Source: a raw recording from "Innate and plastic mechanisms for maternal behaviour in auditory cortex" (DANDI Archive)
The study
Pups away from the nest emit ultrasonic distress calls, and virgin female mice can learn to retrieve them while co-housed with a mother and litter. The authors imaged calcium in excitatory or inhibitory neurons of the auditory cortex of female mice during tones, recorded pup calls and tempo-morphed calls, to ask how much of the cortex's sensitivity to calls is innate and how experience and oxytocin shape it.

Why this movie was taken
It is a baseline recording from a pup-naive virgin female (genotype given as C57BL/6), before co-housing. In vivo two-photon imaging of a calcium indicator (name not recorded) in inhibitory neurons; a cell brightens as calcium rises with firing. Pup calls with altered inter-syllable intervals were played, but sound times are not stored. One grey panel, 228 frames, 0 to 58.11 s, about 0.26 s apart, excerpted from raw frames 438-671 of 1220. A centred running mean of 7 frames (1.8 s) and 1.3 px smoothing blur fast changes; fine flickering grain is photon noise. Fixed contrast, gamma 0.85, enlarged 1.5-fold; no motion or bleaching correction; scale not recorded; the picture may be rotated or mirrored.

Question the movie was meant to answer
Do inhibitory neurons in the auditory cortex of a pup-naive female change their calcium signal while tempo-morphed pup calls are played, and if so, which cells and when?

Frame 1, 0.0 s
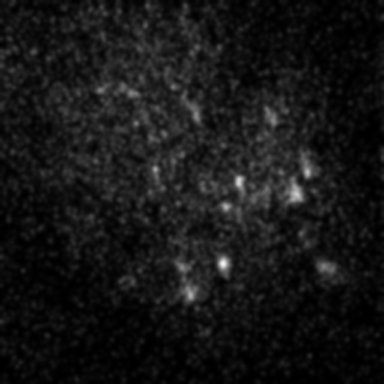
This is the auditory cortex of a virgin female that has not yet lived with pups, viewed through its inhibitory neurons. These GABA-releasing cells are a sparse minority in cortex, and elsewhere they are known to set the gain, timing and tuning of neighbouring excitatory cells. When sound-driven input from thalamus and local excitatory cells makes them fire, calcium enters through voltage-gated channels and binds the indicator. The signal rises quickly and decays over hundreds of milliseconds or longer, so it reports bursts of firing better than single spikes. Altering the intervals between call syllables asks whether this inhibition already follows pup-call tempo before maternal experience.

At the start, about ten scattered cell bodies or thick processes stand out from a dim haze, which is probably labelled dendrites and axons plus out-of-focus cells. One compact soma is the strongest; another is triangular and tapers into a process, and a small one trails a thin neurite. A few fainter cells look like rings, as expected when indicator fills cytoplasm but not the nucleus. One frame cannot separate active cells from those with more indicator or better focus, so these levels serve only as each cell's own reference.

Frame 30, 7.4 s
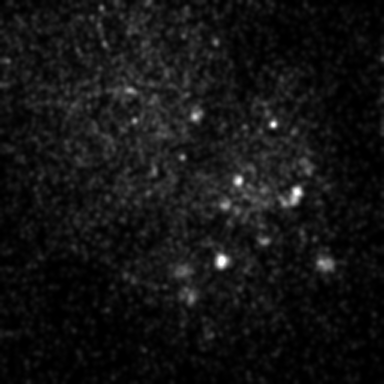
The neuropil and several inhibitory somata brighten together at once, so a brief shared calcium rise is possible. The haze of labelled dendrites and axons gains nearly a fifth by about 1.3 s, while the elongated cell, both central somata, a cell at the edge of the haze and the beaded neurite also strengthen; all then decline by about 4 s, and the neuropil keeps easing to its low near 7.4 s. A volley of firing followed by calcium clearance would look like this. In visual cortex such neuropil signal pools the processes of many cells (PMC5519560), so it can report activity that few visible somata share.

Other cells differ. The strongest soma stays very bright, its core at the display limit, and the soma below it rises until about 4 s and then falls by half. A small soma appears as a sharp point from about 7 s. The smeared first outlines become compact by 1.3 s and the triangular cell has a side lobe by 7.4 s, so slight tissue movement contributes, and the first frame is a poor reference.

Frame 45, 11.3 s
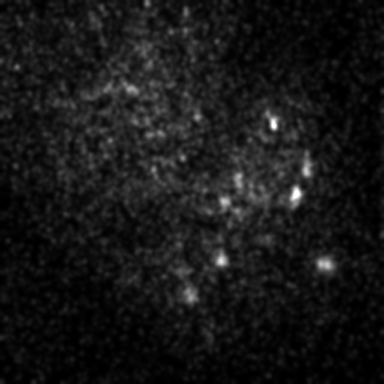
The inhibitory cells pass through a quiet stretch and then begin to brighten together. The neuropil sits at its lowest from about 7.5 to 10 s, when the elongated cell reaches its minimum near 8.2 s and the soma below the strongest one fades to a third of its earlier peak, as expected if firing had slackened and calcium was being cleared. The formerly strongest soma dims only after about 8.5 s, just below the display limit, so that decline is real.

From about 10.5 s the haze climbs by roughly a fifth, and the elongated cell, the soma below the strongest one, the lower central soma and the outermost soma rise with it. This is a candidate shared calcium rise. The upper central soma keeps weakening and so stands apart. A faint soma near the strongest one is best seen at 8.2-8.7 s and is gone by 10.5 s, and the triangular cell loses its side lobe. These could be separate calcium changes or a small shift of the imaging plane.

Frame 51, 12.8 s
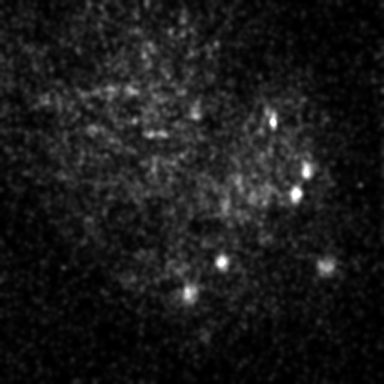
The neuropil and several inhibitory somata now surge together, a better sign of shared calcium entry than anything before. Haze in the labelled dendrites and axons strengthens by another fifth in 1.5 s, about 50% above its low near 8 s. The total light of the formerly strongest soma, the soma below it and the elongated cell rises by more than half. All three also look more compact, but gathering smeared light into a smaller spot would not add to its total, so tissue settling alone does not explain the gain. Firing across many inhibitory cells and their processes, driven by sound, arousal or ongoing cortical activity, would.

Not every cell follows. Both central somata fade into the brighter neuropil by 12.8 s and the outermost soma hardly changes, so the response is selective or some cells were silent. The triangular cell rounds up while gaining only a little light. Some movement remains likely, but the neuropil's fine pattern persists while its strength changes.

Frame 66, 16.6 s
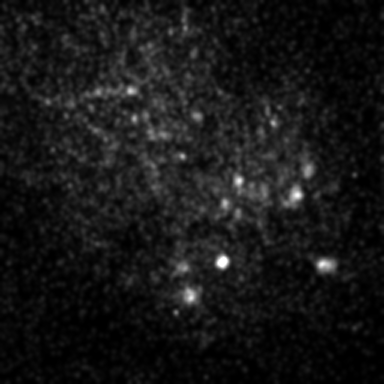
The shared surge of the inhibitory network reaches its height and subsides. The neuropil peaks at about 13.8 s, some 60% above its earlier low, then loses half of that gain by 15.4 s. The elongated cell follows with a fall of nearly half in total light, and the triangular cell loses a quarter. A volley of firing followed by calcium clearance would give this rise over about 3 s and fall over 3 s, though the running mean broadens it. Blood-volume changes also alter two-photon signals, but in a calcium-insensitive protein they were about 1% at locomotion onset (PMC12119086), far less than here.

Other cells keep their own timing. The lower central soma returns first, peaking near 15.4 s, and the upper one is brightest by 16.6 s. The outermost soma gains half again by 15 s. The small soma with the thin neurite stays bright until about 14.8 s and then falls steeply. The triangular cell regains its side lobe, so a small change of view also occurs, or a neighbouring process fills with calcium.

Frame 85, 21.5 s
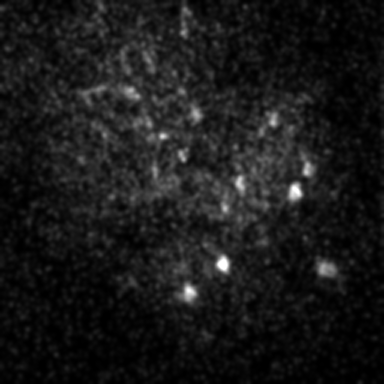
One inhibitory soma makes a large rise of its own here. The cell below the strongest one dims until about 18.2 s, then nearly doubles by 20.0 s, reaching the display limit and staying high. The cell at the edge of the haze brightens strongly in the same seconds, to a maximum near 19.5 s, and then fades. Both events come while the neuropil stays level at an intermediate strength, so they look like firing in individual cells more than a network-wide surge; refocusing of these two cells is the alternative.

The elongated cell sinks to its lowest at about 20.5 s and recovers by 21.5 s as the neuropil begins to climb again, by about an eighth, with the lower central soma. That coupling recalls 11-14 s. The outermost soma peaks near 17 s, looks notched at 17.4-18.2 s, probably where the plane crosses its indicator-poor nucleus, and then dims by more than a third. The triangular cell softens and becomes compact again by 20.0 s, so slight movement is still part of the picture.

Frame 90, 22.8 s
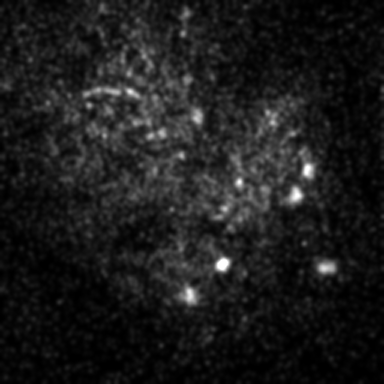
A second large surge runs through the inhibitory network, so the cells are not changing separately. The neuropil strengthens by nearly a fifth in 1.3 s and approaches its peak, about nine seconds after the previous one. The elongated cell rises with it, gaining two thirds in total light, and the outermost soma gains about a fifth. The beaded process joins into a nearly continuous arc, as expected if calcium rises along its length and lifts more of it above the noise. The elongated cell also rose with the neuropil at 11-13 s, which makes shared firing more likely than a chance change of focus.

It is not a response of every cell. The upper central soma shrinks to a small spot as its surroundings brighten, and the triangular cell, already near the display limit, widens to a triangle with a side lobe. The strongest soma and the one below it are also at or near the limit, so further calcium rises there would be hidden. Sound times are missing, so calls cannot be named as the cause.

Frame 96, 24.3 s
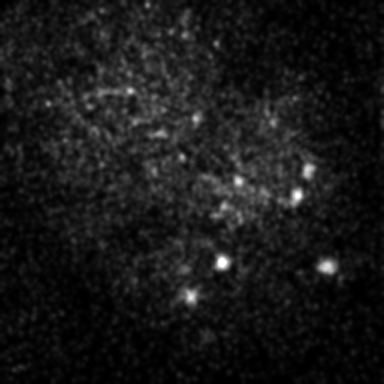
The second surge ebbs across the inhibitory network. The neuropil peaks just before 23 s and loses about a sixth of its strength by 24.3 s. The elongated cell, its formerly triangular neighbour and the soma below the strongest one each lose about a fifth of their light, and the cell at the edge of the haze loses nearly half. A joint fall over a second or two after a joint rise is what calcium clearance after a shared bout of firing would give, though the running mean widens it.

The beaded neurite dims until mainly one end stands out, in step with the haze, so its shortening is probably lower calcium or signal slipping below the noise, without needing a new optical section. The triangular cell loses its side lobe and becomes compact, which may be a small movement or a neighbouring process fading. The outermost soma fills out and gains a little, and the upper central soma recovers slightly, so a minority runs against the trend. These opposite changes rule out bleaching as the main cause.

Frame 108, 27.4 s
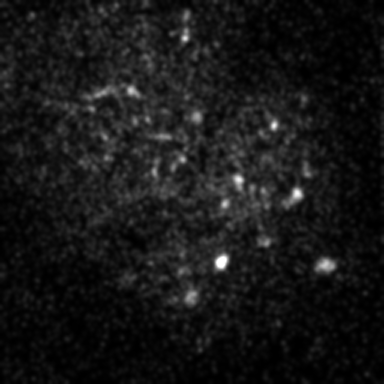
As the neuropil sinks toward rest, the inhibitory cells split into two groups. The elongated cell keeps fading until only a thin streak remains, losing well over half its light, and the soma below the strongest one loses a third; both rose with the last surge, so falling calcium is a natural reading. The formerly triangular cell regains its side lobe from about 25.9 s.

Meanwhile other cells brighten. The small soma that earlier trailed a thin neurite returns as a compact point and doubles from 25 to 27.5 s. The faint cell near the strongest one emerges from about 26 s, and both central somata strengthen, the lower condensing from a diffuse patch. Since the haze is not rising, this is no network-wide surge. These cells could be firing while the others are quiet, or a slight shift of plane could favour them. The beaded neurite nearly disappears near 25.5 s and returns as a bent arc. The strongest soma stays at the display limit, so modest changes there cannot be seen.

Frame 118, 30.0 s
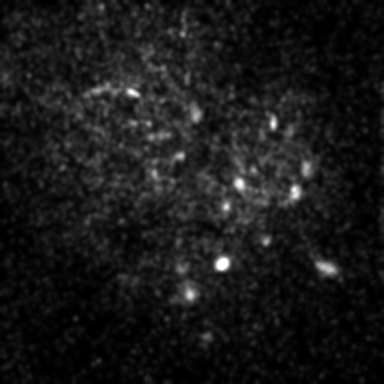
A third surge begins in the inhibitory network. The neuropil bottoms at about 28.4 s and gains a fifth by 30.0 s, and the elongated cell rises with it, widening from a thin streak into a soma of nearly twice the light. The soma below the strongest one, the cell at the edge of the haze and both central somata also strengthen, while the strongest soma, clipped at its core, spreads to its largest bright area so far. Renewed firing with calcium entry in cell bodies and processes would recruit them in this way, and it repeats the elongated cell's link with the neuropil at 11-13 and 21-23 s.

The formerly triangular cell does the opposite at first, dimming to about 29.2 s and becoming narrow and notched before recovering. The outermost soma turns diffuse and re-forms as a tilted band without gaining light. Those outlines suggest a little movement. The small soma stays bright until 29.4 s and then stretches, so its earlier rise is outlasting any brief burst.

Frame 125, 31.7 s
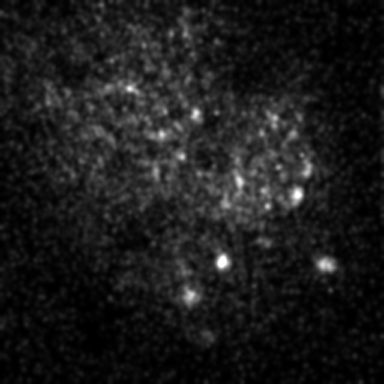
The third surge reaches its height. The haze of labelled dendrites and axons has been building since about 29 s and peaks near 31.6 s, some 40% above its last low and close in size to the second surge. The soma below the strongest one, the cell at the edge of the haze and the formerly triangular cell gain light with it, the last filling out into a broad, rounded profile. Calcium entry in many inhibitory processes at once explains this spread better than refocusing, because the neuropil brightens everywhere while keeping the same fine pattern. New point-like spots could be varicosities or dendrites raised above the noise.

The somatic pattern is not identical from one surge to the next. The elongated cell, a strong participant before, thins to a curved sliver without further gain. The lower central soma dissolves into the brighter haze, its upper partner narrows, and the small soma that had stayed bright fades. Selective firing could do this, and a slight shift of plane could contribute.

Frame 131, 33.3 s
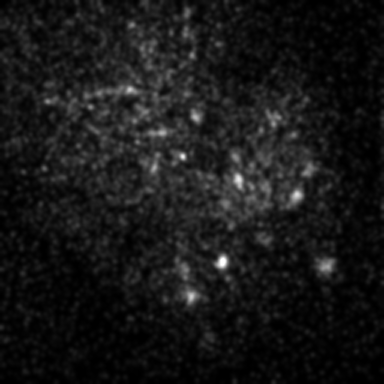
The third surge collapses through most of the inhibitory network. The neuropil fades from about 32 s and loses nearly a fifth by 33.3 s. The formerly triangular cell, the elongated cell, the soma below the strongest one, the outermost soma, the cell at the edge of the haze and even the strongest soma each lose about a quarter of their light. Firing that stops together, with calcium then cleared, would give this joint decline, drawn out by the running mean. The softening of several outlines follows partly from the lower signal, although slight defocus could add to it.

Two cells break the pattern. The upper central soma strengthens to a maximum near 32.8 s, and the faint cell near the strongest one begins to return. The beaded neurite also extends into a long, nearly straight line as a shorter process runs almost parallel to it. Local calcium in these processes is possible, as is their lying better in the plane. The surge was therefore broad but not universal.

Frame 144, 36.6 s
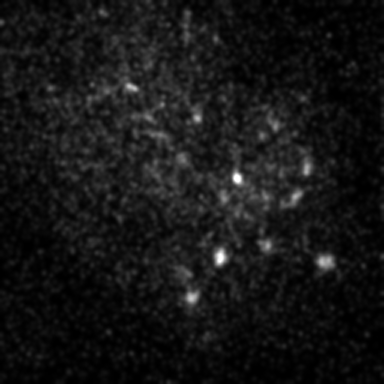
The upper central inhibitory soma makes the clearest rise here, separate from any large network surge. It weakens into a thin, two-part profile by 34.3 s, becomes compact by 35.6 s and ends brighter than at 33.3 s, with a faint process leading from it. A burst of firing could add calcium, but would not turn a split profile into a rounded soma. The neuropil's fine pattern also matches earlier views less well around 35-37 s than before, so a small shift of the plane is more likely here than in the preceding surges.

Several neighbours recover in the same two seconds. The elongated cell re-forms from its faint patch, and the soma below the strongest one, the outermost soma and the faint cell near the strongest one all gain signal from about 34 to 36 s. The neuropil shows only a small bump near 35.3 s within its decline to rest. The formerly triangular cell fades and regains its side lobe, and the strongest soma shrinks a little. Modest firing in a subset and movement both remain possible.

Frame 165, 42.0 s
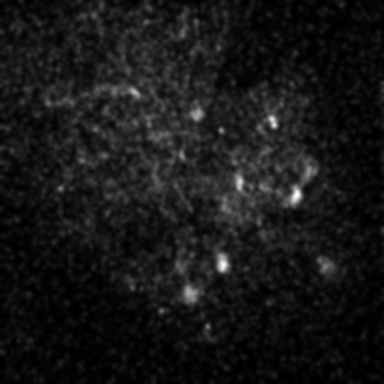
A small inhibitory soma, the one that earlier trailed a thin neurite, makes the largest rise here while the network around it is quiet. It is faint until 37.4 s, compact by 38.4 s, and stays at the display limit until about 41.5 s before dimming into two parts. It was also bright at 7-15 s and 27-30 s, so this is a repeated state. Because the neuropil lies flat near its low, sustained firing in this one cell is possible; a slight shift of plane that favours it is the alternative, since the lower central soma condenses and dissolves over nearly the same window.

The elongated and formerly triangular cells fall to their lowest as the neuropil rests, which suits low firing. From about 41.2 s the haze starts to climb, the triangular cell more than doubles from its low by 42.0 s and the elongated cell returns as a curved profile. A new shared rise seems to be starting. The outermost soma becomes diffuse and dim, and the faint cell near the strongest one disappears.

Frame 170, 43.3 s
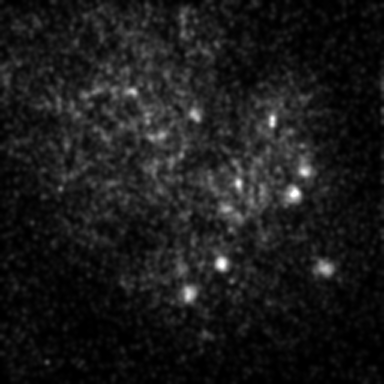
A fourth surge sweeps the inhibitory network. The neuropil strengthens by about a fifth in 1.3 s, and the cells brighten with it: the outermost soma gains three quarters in total light, the elongated cell nearly half, and the lower central soma, the soma below the strongest one, the cell at the edge of the haze and the formerly triangular cell also rise. A real gain in light across haze and somata points to calcium entering many cells and processes together, which sharpening alone would not supply. The elongated cell again rises with the neuropil, as in three earlier episodes.

Some details still belong to movement or to individual cells. The elongated cell changes from a curved profile through a diffuse one to a compact soma, and the strongest soma loses its lengthened outline without a measurable gain, its core being clipped. The upper central soma and the small soma do not join; the latter stays split and weaker than before. Without sound times, a call is only one possible trigger, alongside arousal or ongoing cortical rhythm.

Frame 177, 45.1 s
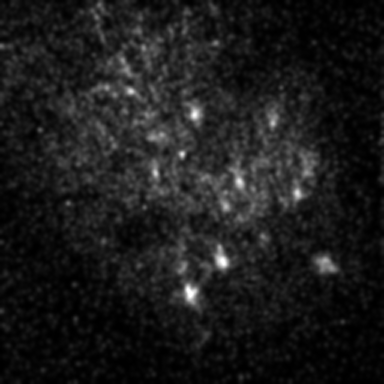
The fourth surge peaks, and the inhibitory cells reach their maxima in sequence. The elongated cell is brightest near 44.0 s, the neuropil at about 44.3 s, half again above its last low, and the cell at the edge of the haze near 45.1 s; the soma below the strongest one is still climbing to the display limit. Somata that fire at different moments within one bout, or clear calcium at different rates, would stagger in this way.

The elongated cell and its formerly triangular neighbour lose signal together by 45.1 s, each by about 40%, while the haze remains strong. They therefore leave the event first; calcium clearance can explain the loss, although their softened outlines allow some defocus. The strongest soma gains a short process from 43.8 s and fine branching neurites emerge in the haze from about 44.5 s. These are probably dendrites and axons that filled with calcium enough to stand out, since the neuropil pattern around them is preserved. The small soma becomes diffuse.

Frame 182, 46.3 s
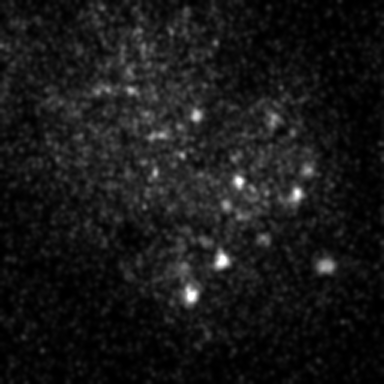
The fourth surge subsides in the neuropil while several inhibitory somata stay bright or recover, so somata and processes are not simply one signal. The haze loses about a sixth of its strength by 46.3 s, as calcium clearance in dendrites and axons would cause, and the branching neurites fade with it. The upper central soma becomes compact and reaches the display limit by 45.6 s, the formerly triangular cell regains more than a third of its light and its side lobe, and the soma below the strongest one is at its maximum. Late or prolonged firing in these cells is possible; in striatal cholinergic interneurons, too, the neuropil signal rose before the somata (PMC6338468).

The strongest soma gains light in total although its process shortens. The elongated cell gathers from a diffuse patch into a small soma but does not recover, and the cell at the edge of the haze shrinks. Refocusing could assist the changes of outline, but the neuropil's fine pattern remains that of earlier frames.

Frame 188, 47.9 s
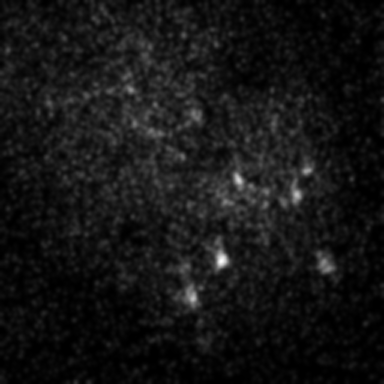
The whole inhibitory network quietens. Nearly every tracked soma loses signal over about 1.6 s as the neuropil returns to rest: the soma below the strongest one falls by almost half, the upper central, formerly triangular and outermost somata by more than a third, the strongest by a fifth, and the faint cell near it and the cell at the edge of the haze nearly vanish. Movement smears light without removing it, so a joint loss of total light fits calcium clearance after the fourth surge better than sideways motion; bleaching would not be so sudden.

Some outlines do lengthen along a similar axis, the triangular cell drawing into a streak by 47.4 s, and the strongest soma regains a short process, so a slight shift of the tissue probably accompanies the fall. The elongated cell, already dim, narrows and changes least at its brightest point. No time of sound offset is known, so this quiet period cannot be matched to the end of a call.

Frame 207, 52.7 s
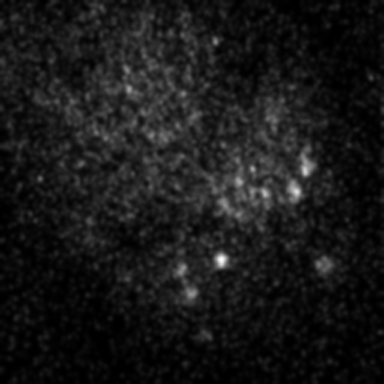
After a quiet trough, a fifth surge starts in the inhibitory network. The neuropil is near its lowest at about 50.2 s, then climbs by roughly a third from 51.2 to 52.7 s, with the fastest gain in the last second. The elongated cell more than doubles from its diffuse patch into a tapering soma, and the formerly triangular cell recovers with a broader profile. The strongest soma, which at 50.2 s drops well below the display limit, climbs back. Renewed firing in cells and labelled processes would do this, as in the four earlier surges.

The tissue also moves a little here. The neuropil's fine pattern matches other times least well around 50 s, though weak signal contributes, and the strongest soma loses its process by 49.4 s. Some cells do not follow: the upper central soma fades to a faint spot, the soma below the strongest one ends dimmer, and the outermost soma nearly vanishes near 51.2 s and only partly returns. Selective recruitment and slight refocusing both fit those cells.

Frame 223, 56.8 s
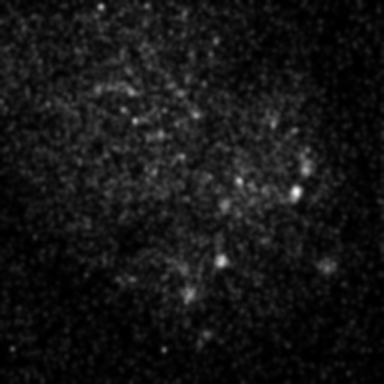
The neuropil and several inhibitory somata complete the fifth surge, which resembles the earlier ones in size and course. The haze peaks at about 53.5 s, half again above its low, falls halfway by 55.3 s and is back at rest by 56.8 s. The elongated cell peaks near 53.8 s and fades along the same path; the cell at the edge of the haze, the soma below the strongest one, the upper central and the outermost somata peak between 53.8 and 54.3 s. A volley of firing, then calcium clearance, would produce this, with the running mean broadening it. Its recurrence every nine to thirteen seconds makes a regular driver possible, but without sound times it cannot be tied to calls.

The strongest soma dims from about 54.8 s and leaves the display limit, so its loss is real. The formerly triangular cell dims until 55.8 s and then brightens again as it becomes compact, which bleaching cannot explain. The beaded neurite re-forms as an arc and the lower central soma condenses, so slight refocusing may add to the picture.

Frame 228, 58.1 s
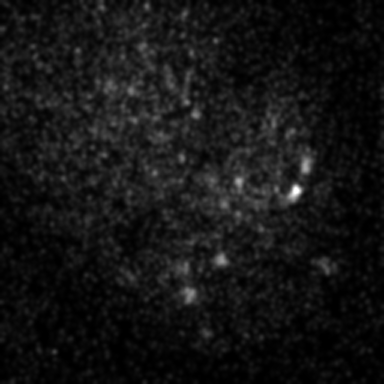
The inhibitory network ends the recording at rest. The neuropil stays near its low from 56.8 to 58.1 s and no new surge begins. The strongest soma keeps losing light and broadens as it loses its process, and the outermost and lower central somata weaken; lower firing fits, though a slow loss of focus could contribute. The formerly triangular cell moves the other way, gaining a fifth and extending a tail, so general bleaching is not the cause. The beaded arc breaks up as two fine neurites form a V, all near the noise level, where small calcium changes or slight movement decide what is seen.

Across this excerpt, inhibitory signals do change. After a smaller rise at the start, the neuropil surged five times, peaking near 13.8, 22.8, 31.6, 44.3 and 53.5 s, and the elongated and triangular cells gained light in all five. These are the best candidates for shared calcium activity. Whether calls, arousal or an internal rhythm drove them cannot be told without sound times.

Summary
Inhibitory neurons are known to set the gain and timing of auditory cortical excitation, and their indicator brightens as firing lets calcium in. The main event here is recurrent: after a small rise at 1.3 s, the neuropil of labelled dendrites and axons surged five times, peaking near 13.8, 22.8, 31.6, 44.3 and 53.5 s, each time 30-60% above the preceding low, with a rise and fall of a few seconds. The elongated cell gained 40-130% in total light in all five surges and the formerly triangular cell 20-80%. The soma below the strongest one and the outermost soma joined some. The upper central soma and the small soma largely kept their own time; the small one was bright at 7-15, 27-30 and 38-42 s. The strongest soma was clipped at the display limit in about three quarters of frames, so its changes are mostly hidden until it faded after 55 s. Outlines such as the side lobe changed, so the tissue moved slightly, most clearly near 35-37 and 50 s. But the neuropil's fine pattern was nearly as similar 38 s apart as 2 s apart, so one plane was largely kept and refocusing does not explain the surges. Calcium is the likelier cause.

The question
Partly answered. Inhibitory cells do change their signal, most clearly the elongated and triangular cells together with the neuropil in the five surges; the soma below the strongest one also nearly doubled at 18-20 s and the small soma rose at 38-42 s, both without a surge. No rise included every cell. Sound times are missing and the 1.8 s averaging hides syllable-scale timing, so neither a response to call tempo nor its absence is established in this pup-naive female.

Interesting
1. The surges came 9-13 s apart, and two other recordings from this mouse, with the same or other pup calls, also show rises mostly about 10 s apart. Calls repeated at some such interval could drive them, or a slow arousal or vascular rhythm. Blood-volume effects alone seem too small: a calcium-insensitive protein changed by about 1% at locomotion onset (PMC12119086). I am confident of the surges, not of their trigger. Logged sounds and silent control periods would decide.

2. The neuropil was a steadier reporter than any one soma. In mouse visual cortex neuropil responses are also more reliable than those of neighbouring cells (PMC5519560). Here, many unseen inhibitory processes could be recruited together while each soma joins only sometimes. Moderate confidence. Sparse labelling with faster imaging would test which cells' processes carry it.

3. Some outlines recurred, such as the side lobe. Movements of several microns in depth do occur in behaving mice, but alter somata relatively little (PMC7318612), and locomotion itself can raise interneuron activity in visual cortex (PMC5030095). Movement and firing may therefore share a cause. Running, pupil and face video, with a calcium-insensitive second fluorophore, would separate them.

